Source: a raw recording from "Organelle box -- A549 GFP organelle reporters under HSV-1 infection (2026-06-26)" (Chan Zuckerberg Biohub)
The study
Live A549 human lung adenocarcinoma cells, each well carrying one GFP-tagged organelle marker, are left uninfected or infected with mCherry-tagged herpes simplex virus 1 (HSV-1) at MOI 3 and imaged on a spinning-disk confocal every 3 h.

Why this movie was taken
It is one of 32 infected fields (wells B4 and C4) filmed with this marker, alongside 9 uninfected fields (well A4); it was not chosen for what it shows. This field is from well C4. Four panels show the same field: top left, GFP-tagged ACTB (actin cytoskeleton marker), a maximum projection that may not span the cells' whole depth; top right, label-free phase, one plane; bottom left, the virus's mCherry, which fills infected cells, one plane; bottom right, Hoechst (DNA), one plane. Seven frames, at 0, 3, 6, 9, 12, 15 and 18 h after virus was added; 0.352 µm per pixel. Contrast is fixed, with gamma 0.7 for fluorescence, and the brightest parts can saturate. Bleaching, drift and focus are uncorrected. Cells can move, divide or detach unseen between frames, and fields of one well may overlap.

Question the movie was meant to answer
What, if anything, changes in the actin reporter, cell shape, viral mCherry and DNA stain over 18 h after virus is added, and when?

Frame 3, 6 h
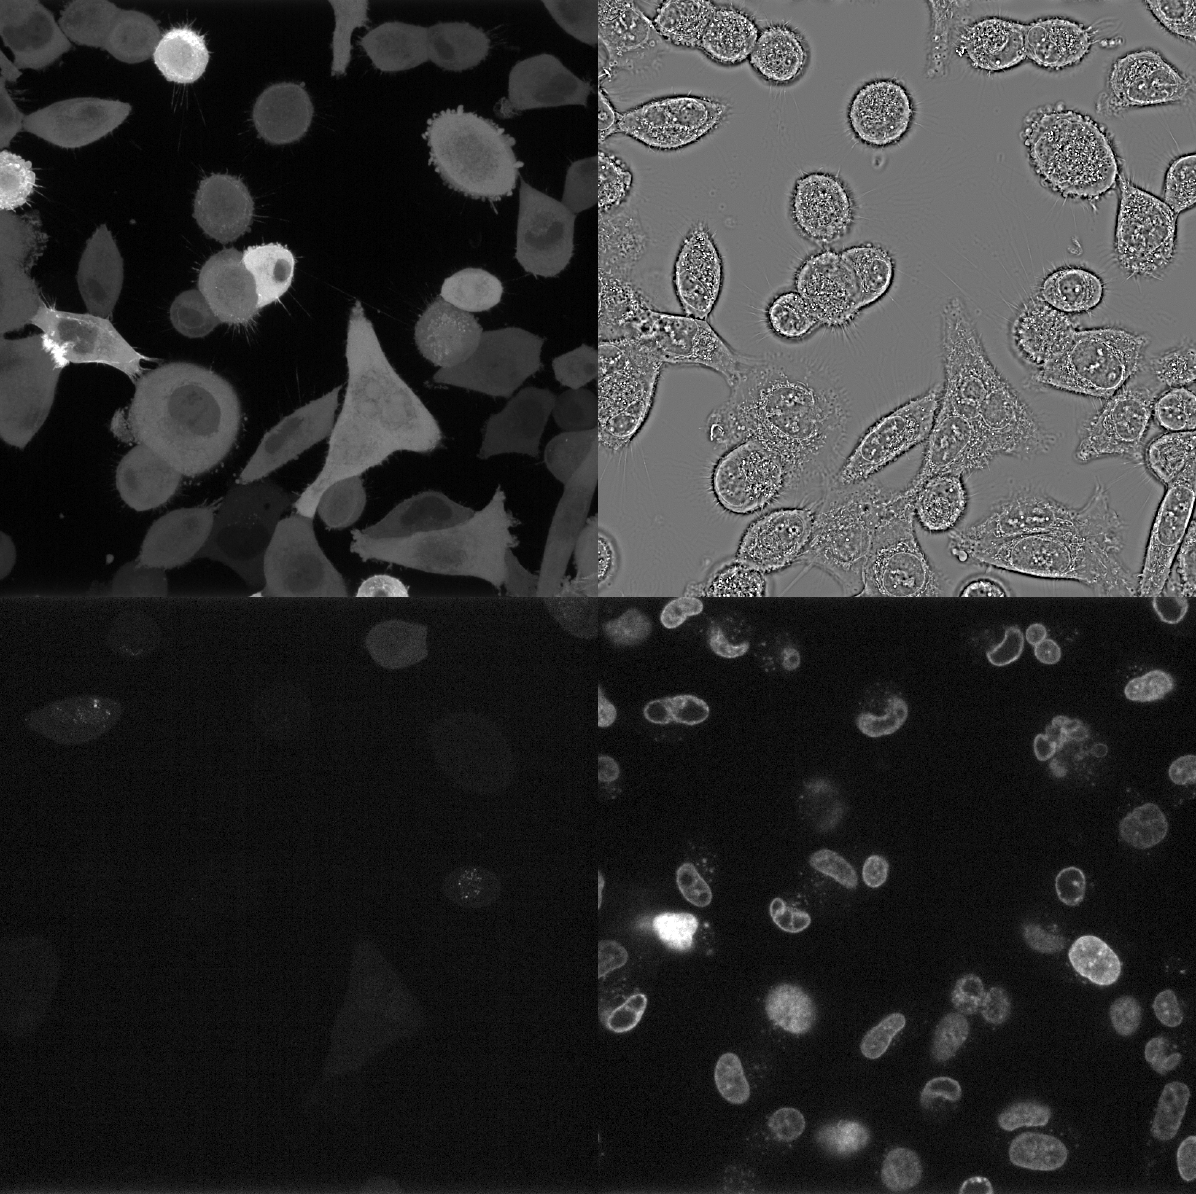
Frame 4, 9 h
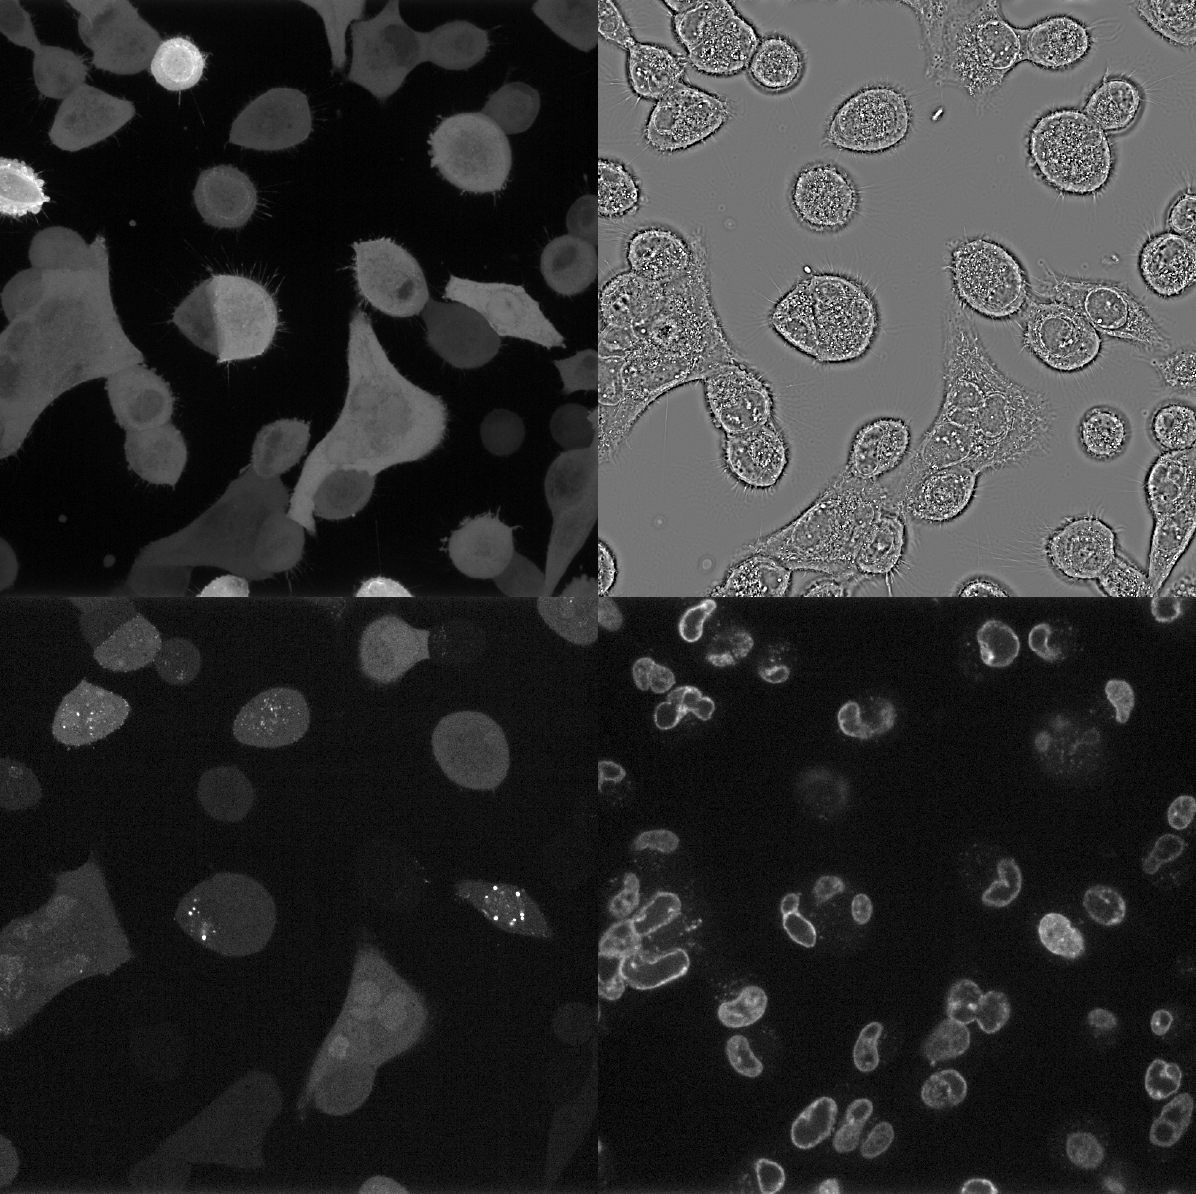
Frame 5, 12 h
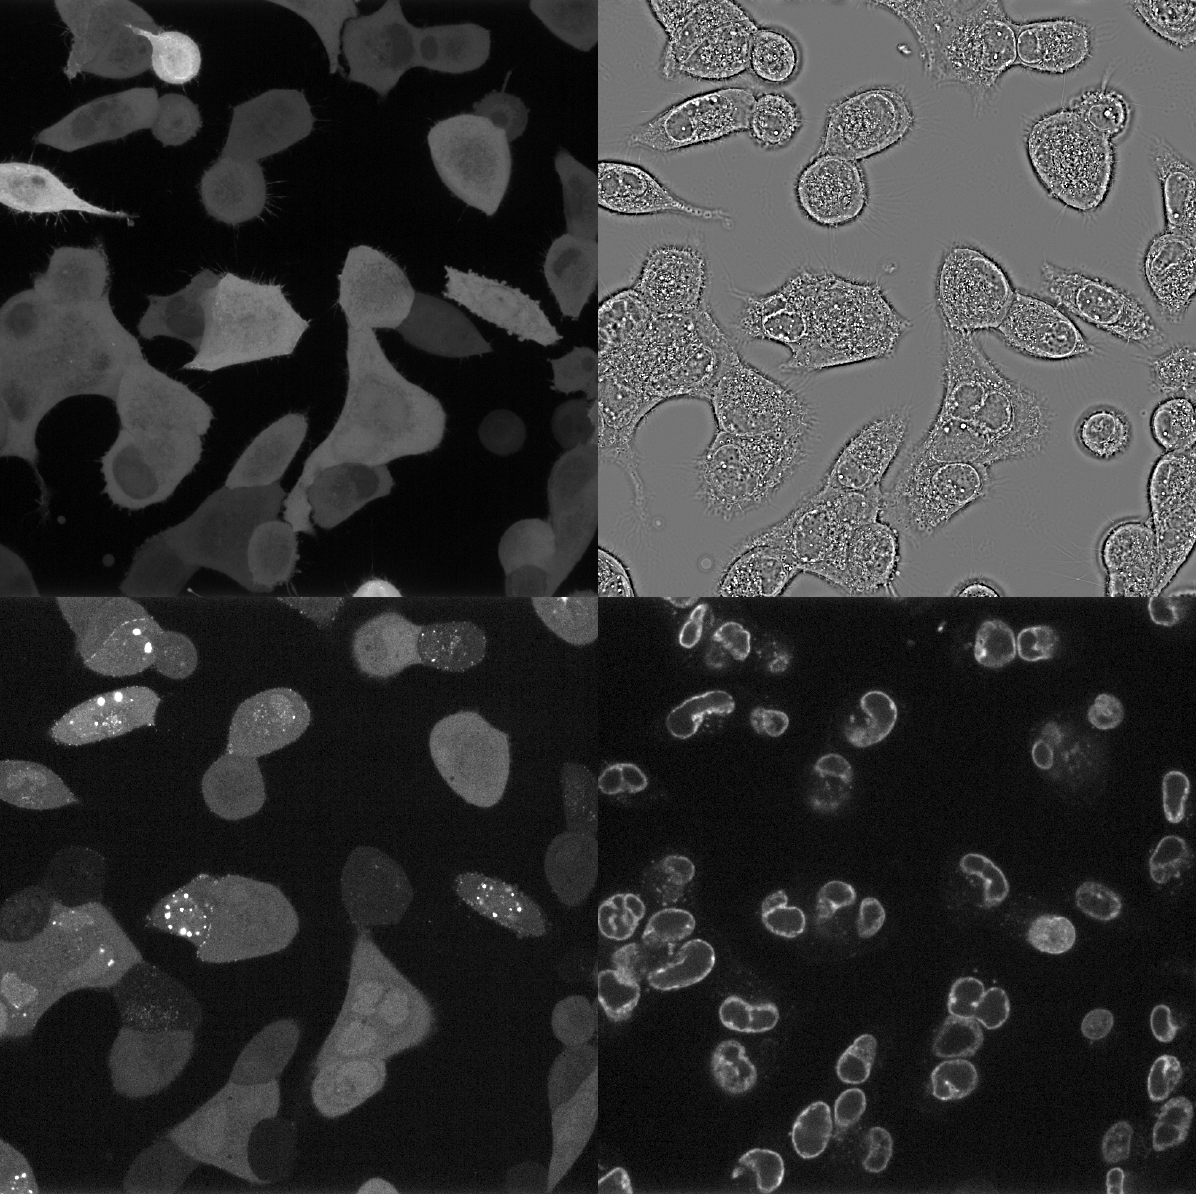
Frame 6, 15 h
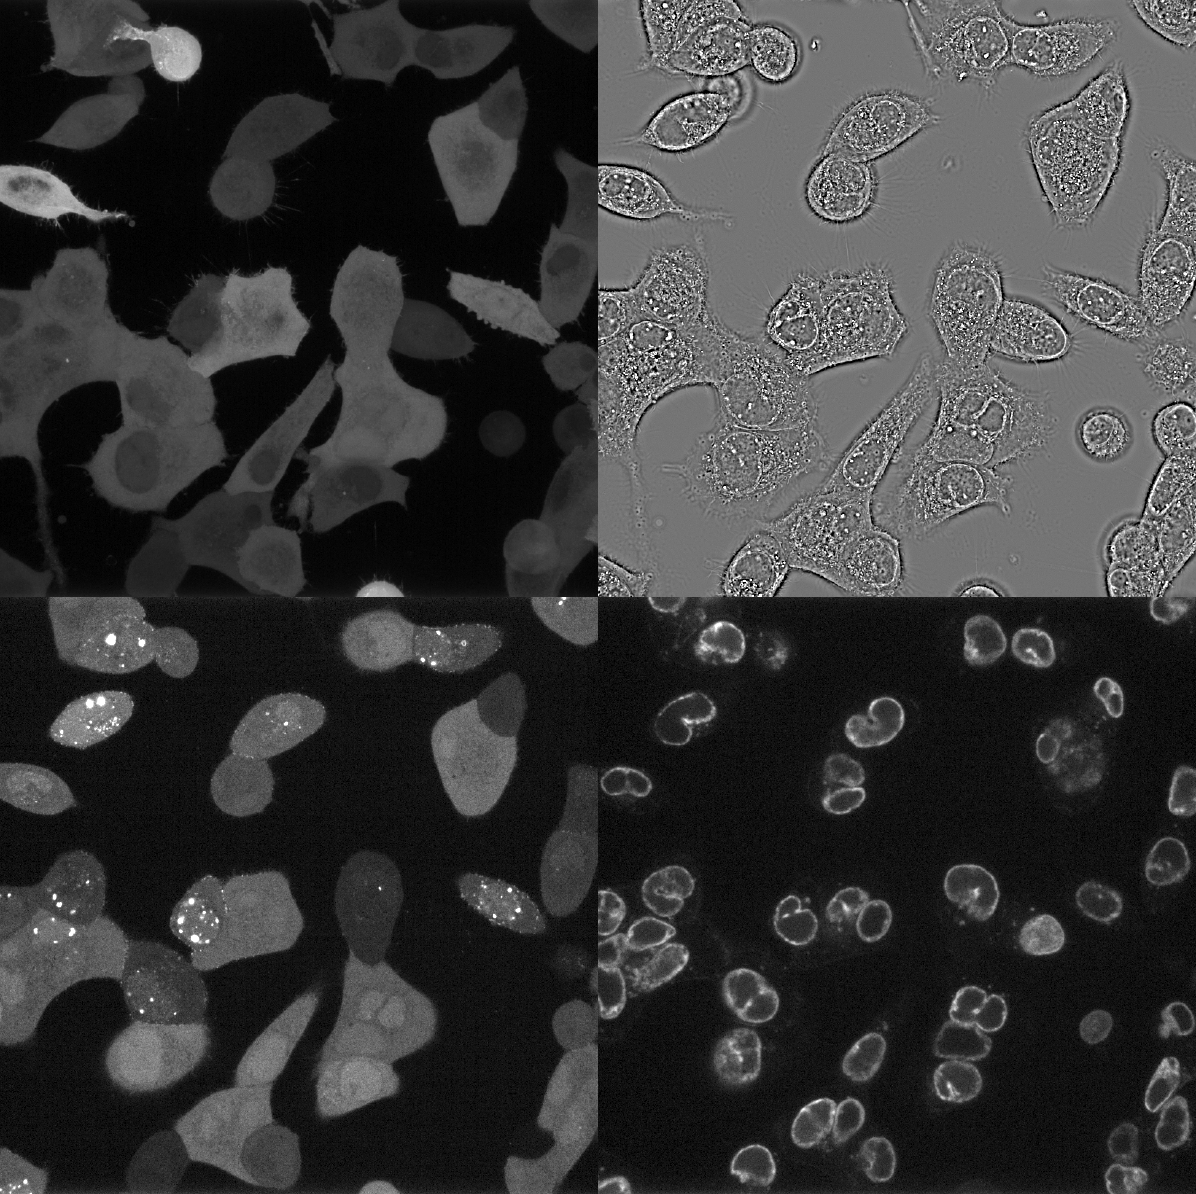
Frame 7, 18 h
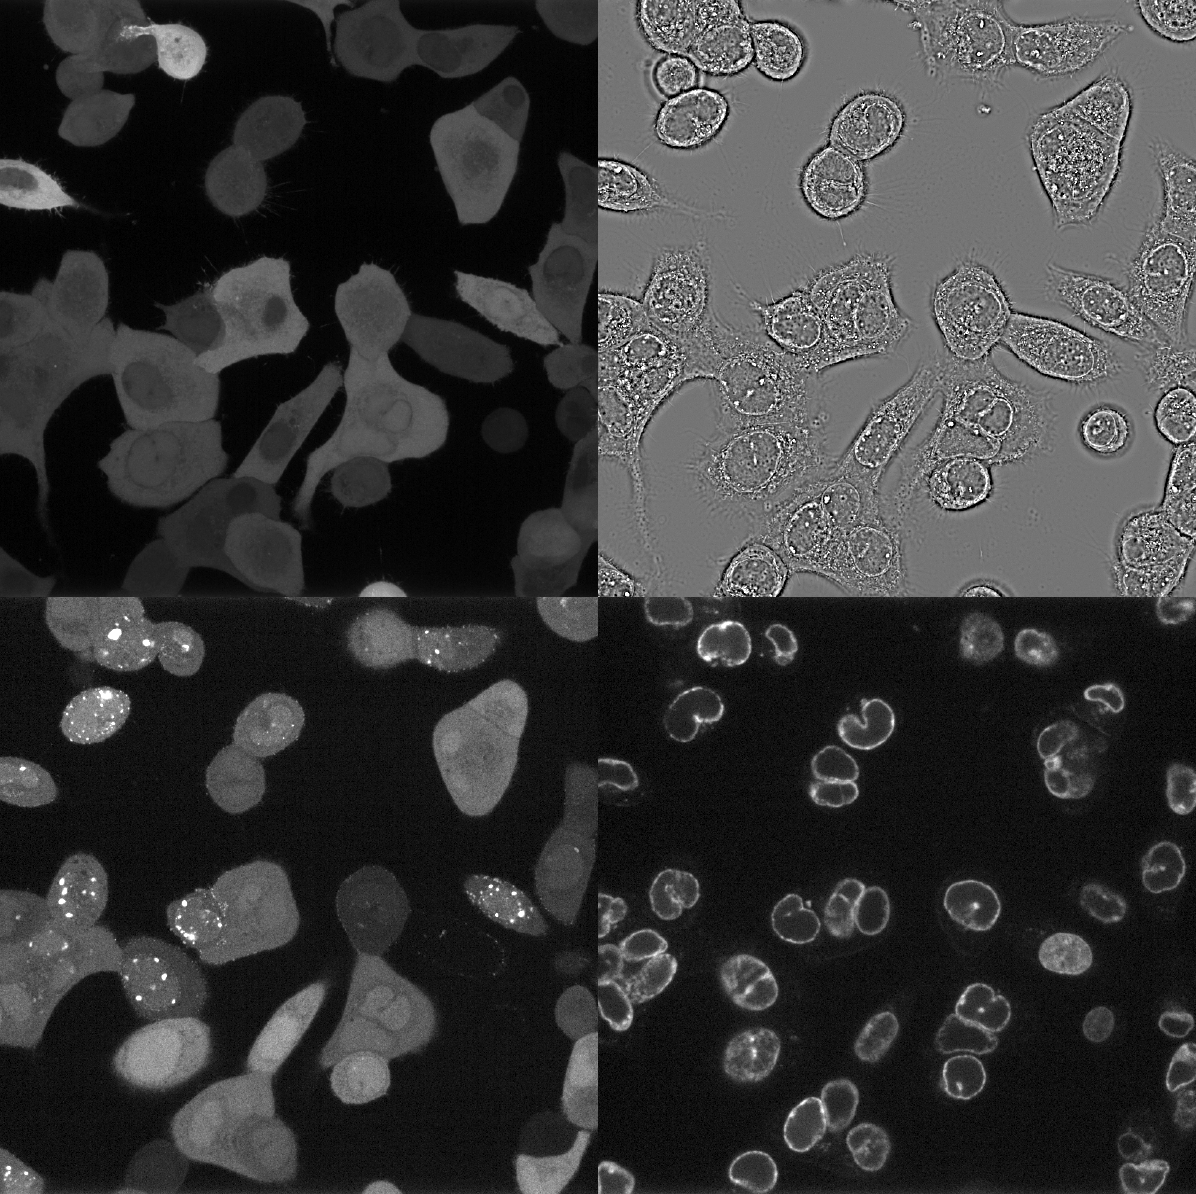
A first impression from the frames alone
The nucleus stops excluding the actin reporter and is instead outlined by a thin actin-reporter rim. Seen: most flat cells at 0-3 h have clearly dark nuclei in the ACTB panel. In the triangular cell from 6 h, the nuclear interiors are close to cytoplasmic level and thin ring outlines appear. The lower left-cluster cell keeps a dark nucleus through 15 h, then loses the contrast and shows a ring at 18 h, after its mCherry rises sharply. Some infected neighbours keep dark nuclei. Known: actin shuttles through the nucleus, and herpesvirus infection has been linked to nuclear actin changes. Inference: infection may alter nuclear actin import or export or nuclear envelope permeability, or build a perinuclear actin shell, at a cell-specific stage. The projection could add cytoplasm above the nucleus, but both cells are spread.

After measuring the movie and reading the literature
Nucleus stops excluding tagged actin in two cells
In 2 of 25 late follow-ups of dark nuclei in herpes-infected cells, the nucleus brightened within three hours to the level of tagged actin in the surrounding cytoplasm while keeping its outline; the thin rim is a dark line and not an actin shell, and whether actin truly entered needs single-plane images.

Limits first. The test that would settle this, single GFP planes through the nucleus, cannot be run on the projections supplied, and the comparison with time-matched uninfected cells is not significant (2 of 25 against 0 of 45, p 0.12; against all 109 uninfected steps p 0.034, post hoc).

A549 cells normally show ACTB-GFP with dark nuclei. The first reader saw two infected cells whose nuclei stopped being dark and gained an actin rim. One is a change, one is not, and the rim is read with the wrong sign.

The lower left-cluster cell changes: nuclear/cytoplasmic GFP 0.69 at 15 h, 1.02 at 18 h, with nuclear GFP up 28%, the largest gain of 12 nuclei tracked in that step. A cell in another well (field_B_4_5) went 0.52, 0.66, 0.97, 1.00 from 9 to 18 h. By movie, clean switches were 1 of 6, 1 of 11, 0 of 5 and 0 of 3 late dark-nucleus steps.

The triangular cell does not change: its presumed precursor was already at 0.92-0.95 at 0 h, and some uninfected cells look alike.

The rim is a GFP dip near the Hoechst rim, 12% deep in the main cell but only 2-4% in the B4 cell, and the averaged alignment is loose (up to 4-5 pixels). That contradicts an actin shell; chromatin or envelope excluding the reporter is inferred.

Could projection have made it? For the population rise (infected median 0.52 to 0.94 by 9 h), yes: nearly all 26 early switches are cells rounding or contracting, and the lower cell itself read 0.9-1.0 when rounded. For the two late switches it is not excluded. Against it, the main cell is spread, the B4 cell is only 8% smaller at ratio 1.00 than at 0.52, and a dark DNA spot shows through both nuclei. For it, the B4 cell shrank 24% in the step when it switched, and the spot was visible before. Five of 42 late high nuclei went back down, some through overlap. Bleed-through is unlikely: 17 of 71 high-mCherry nuclei stay dark.

Seen: two nuclei reaching cytoplasmic level. Inferred: the reporter is inside. Untested: leak or altered transport. No claim is made for infected cells generally.

No paper accompanies the record. Nearest opened work, PMC6584977, shows pore dilation and envelope impairment in fixed HSV-1-infected Vero cells; PMC4999551 asks about filaments, not exclusion. What is left as new is a live timed switch in two cells, not found in ten searches. The archive's stacks can test it.

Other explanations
1. Projection/thickness: cytoplasm above or below the nucleus hides exclusion. It explains the 6-9 h population rise (about 0.85; nearly all 26 early switches round or contract), and the lower cell itself read 0.9-1.0 when rounded at 6-9 h and 0.67 once respread. For the two switches about 0.35: for it, the B4 shrinkage and weak rim; against it, the lower cell is spread at 18 h and DNA marks remain visible.
2. Pre-existing variation: uninfected cells with equal N/C, dark outline and dark nucleoli exist. About 0.85 for the triangular cell; does not explain a timed switch.
3. Perinuclear actin shell: contradicted in the cells profiled, the rim is a GFP dip. <0.05.
4. mCherry or Hoechst bleed-through: 17 of 71 high-mCherry nuclei stay dark, N/C does not follow mCherry, and DNA marks are GFP dips. <0.05.
5. Gross envelope collapse: phase outline and DNA rim persist in both. About 0.1; widened pores or small ruptures are not excluded, since mCherry may cross intact pores anyway.
6. Altered actin transport rather than leak: if entry is real, roughly even with leak.

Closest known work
Nearest: PMC6584977 (opened, passages): wild-type HSV-1 dilates nuclear pores, helped by Us3, and impairs the nuclear envelope in Vero cells at 12-16 h, in fixed cells. Same: late barrier impairment. Left as new: a live, single-cell timed loss of exclusion of an actin reporter, in two cells; leak itself is not shown here.
PMC4999551 (opened, passages): HCMV, but mostly not HSV-1, induces nuclear F-actin; the probe carries an NLS, so exclusion is not tested.
PMC5850386 (opened, passages): review of conflicting nuclear F-actin reports; no direct viral role in regulating the G-actin pool reported.
PMC5378911 (opened, passages): HSV-1 chromatin margination and channels; fits the DNA rim, no actin-entry test in passages read.
PMC13757682 (opened, searched): HSV-1 nuclear remodelling review; nothing on actin entry in passages returned.
PMC6694222 (not opened, abstract): importin-9/exportin-6 control nuclear actin; no virus.

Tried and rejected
Population N/C as evidence of entry: rejected, rounding. All 26 early infected switches inspected and rejected (rounding/contraction, a few overlaps). Of 4 late automatic switches, 2 rejected by eye: overlapping bright neighbour, and shape change without dark rim. Late reversals: 5 of 42, at least two overlaps. Footprint-matched comparison: only 8 isolated uninfected nuclei, uninformative. Automatic count of equal level plus dark rim did not separate groups: 1-3 nuclei per infected time point, 0-1 per uninfected. First signed-rim measure had a gap at the boundary, redone. Footprints in the main movie and B4 whole-component areas that merge with neighbours were unusable.

